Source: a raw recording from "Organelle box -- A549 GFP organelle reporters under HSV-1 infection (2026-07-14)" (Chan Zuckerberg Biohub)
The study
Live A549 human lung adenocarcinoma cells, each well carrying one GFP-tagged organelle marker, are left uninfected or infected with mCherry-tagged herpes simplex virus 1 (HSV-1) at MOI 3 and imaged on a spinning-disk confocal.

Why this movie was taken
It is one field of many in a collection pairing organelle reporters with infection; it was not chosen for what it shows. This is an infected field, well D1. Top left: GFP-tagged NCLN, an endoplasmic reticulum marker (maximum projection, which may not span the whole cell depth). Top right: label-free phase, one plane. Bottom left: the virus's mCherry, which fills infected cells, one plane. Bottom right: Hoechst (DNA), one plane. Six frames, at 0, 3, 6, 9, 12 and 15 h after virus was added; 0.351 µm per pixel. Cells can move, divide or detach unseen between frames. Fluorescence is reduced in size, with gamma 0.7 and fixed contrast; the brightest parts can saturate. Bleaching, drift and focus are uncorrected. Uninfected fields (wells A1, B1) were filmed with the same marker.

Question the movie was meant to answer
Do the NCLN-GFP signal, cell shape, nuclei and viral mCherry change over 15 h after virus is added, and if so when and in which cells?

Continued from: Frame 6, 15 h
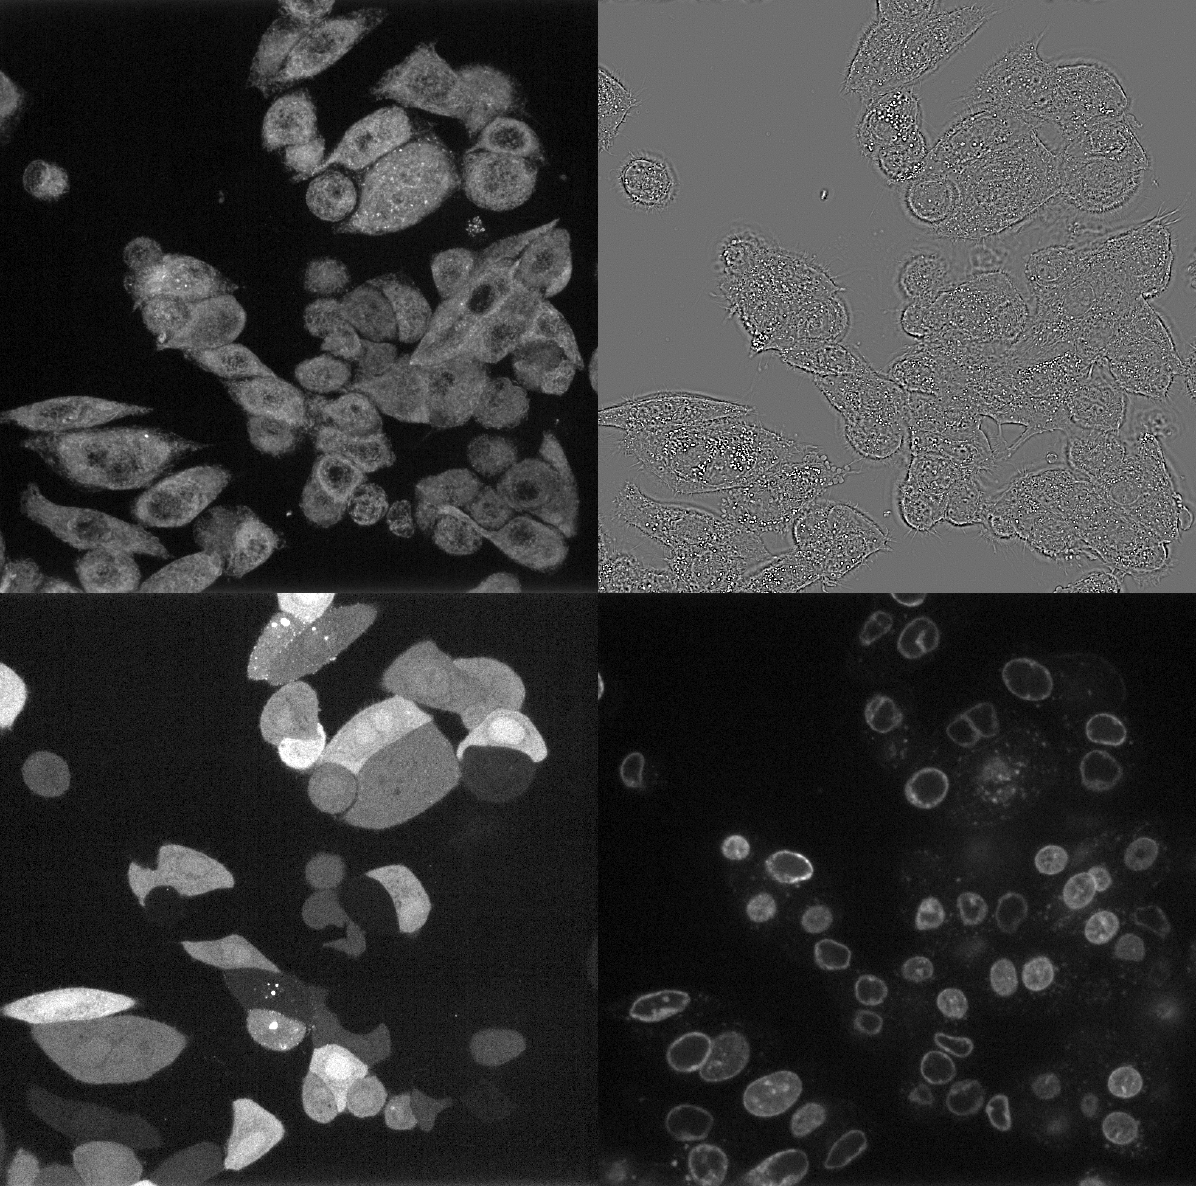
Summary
HSV-1 brings its genome to the nucleus, where viral genes are expressed and DNA replicates; from other work, replication compartments displace host chromatin [PMC6832731] and viral glycoproteins are made at the ER. Here mCherry reports expression and Hoechst the chromatin. At 0 h spread A549 cells show no mCherry, and a few are already dying. At 3 h two cells turn faintly positive, while many others, mostly negative, retract. Clear positives then rise to roughly 8 (6 h), 22 (9 h), 30 (12 h) and 35 (15 h), and most individual cells brighten. This fits unequal, asynchronous expression; secondary spread may contribute late. From 6 h about three quarters or more of scored nuclei in positive cells are a Hoechst rim around a dim interior, probably as replication compartments grow. The cell layer contracts throughout, although some cells re-spread, whereas uninfected fields spread and keep dividing. NCLN stays distributed, without gross ER collapse, but dims in positive and negative cells alike and by more than in uninfected fields. Two lower-margin cells turn granular by 9 h and strongly mottled by 12 h.

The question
Largely yes. Viral mCherry goes from none at 0 h to two cells at 3 h and about 35 at 15 h, with much of the island's right side still negative. Nuclei change mainly in positive cells, convincingly from 6 h (7 of 8 rimmed, against 7 of 47 in negative cells; 20 of 27 against 2 of 22 at 15 h), although one Hoechst plane can misrepresent a nucleus. Shape changes from 3 h in positive and negative cells alike: cell-covered area falls about 28% by 15 h, while three uninfected fields gain about 30-40%, so retraction goes with the infected well but is not predicted by a cell's mCherry. Two other infected fields contract too. NCLN keeps its broad distribution, but its signal per detected nucleus falls roughly 57%, against about 20-30% in two uninfected fields. Bleaching as seen in uninfected wells does not account for all of that; rounding beyond the projected depth and unequal illumination remain possible.

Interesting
1. Chromatin remodelling can precede strong mCherry. An island nucleus is hollow at 6 h while its cell is barely above background, then turns positive by 9 h; the rounded cell beside the giant cell is rimmed at 9 h while weak, then brightens at 12 h. Viral replication may begin before the reporter accumulates. Moderate confidence: about 10-30% of uninfected nuclei also score as rimmed. Test with z-stacks and ICP8 or viral-DNA labelling.

2. mCherry becomes brighter over the nucleus than in surrounding cytoplasm in several cells from 9 h, by roughly 10-50%, most strongly in the bright crescent right of the giant cell and a lower-margin cell; in the giant cell's upper neighbour the excess shrinks with time. This could mean nuclear retention, or simply organelles and cell thickness excluding or diluting cytoplasmic mCherry. The contrast is clear; the cause is uncertain. Test with z-stacks, photobleaching recovery and an untagged-mCherry control.

3. NCLN-GFP dims as much in mCherry-negative as in positive cells: the flat, negative right side loses about half its signal, against about 18-31% in uninfected fields. In other work, host shutoff begins with the Vhs nuclease carried in by the virion [PMC7925104], so cells could lose host protein without expressing mCherry; that these cells took up virus is a guess. Moderate confidence in the extra loss, low in the cause. Test with a vhs-null virus, UV-inactivated inoculum, and viral-genome and ICP4 labelling.

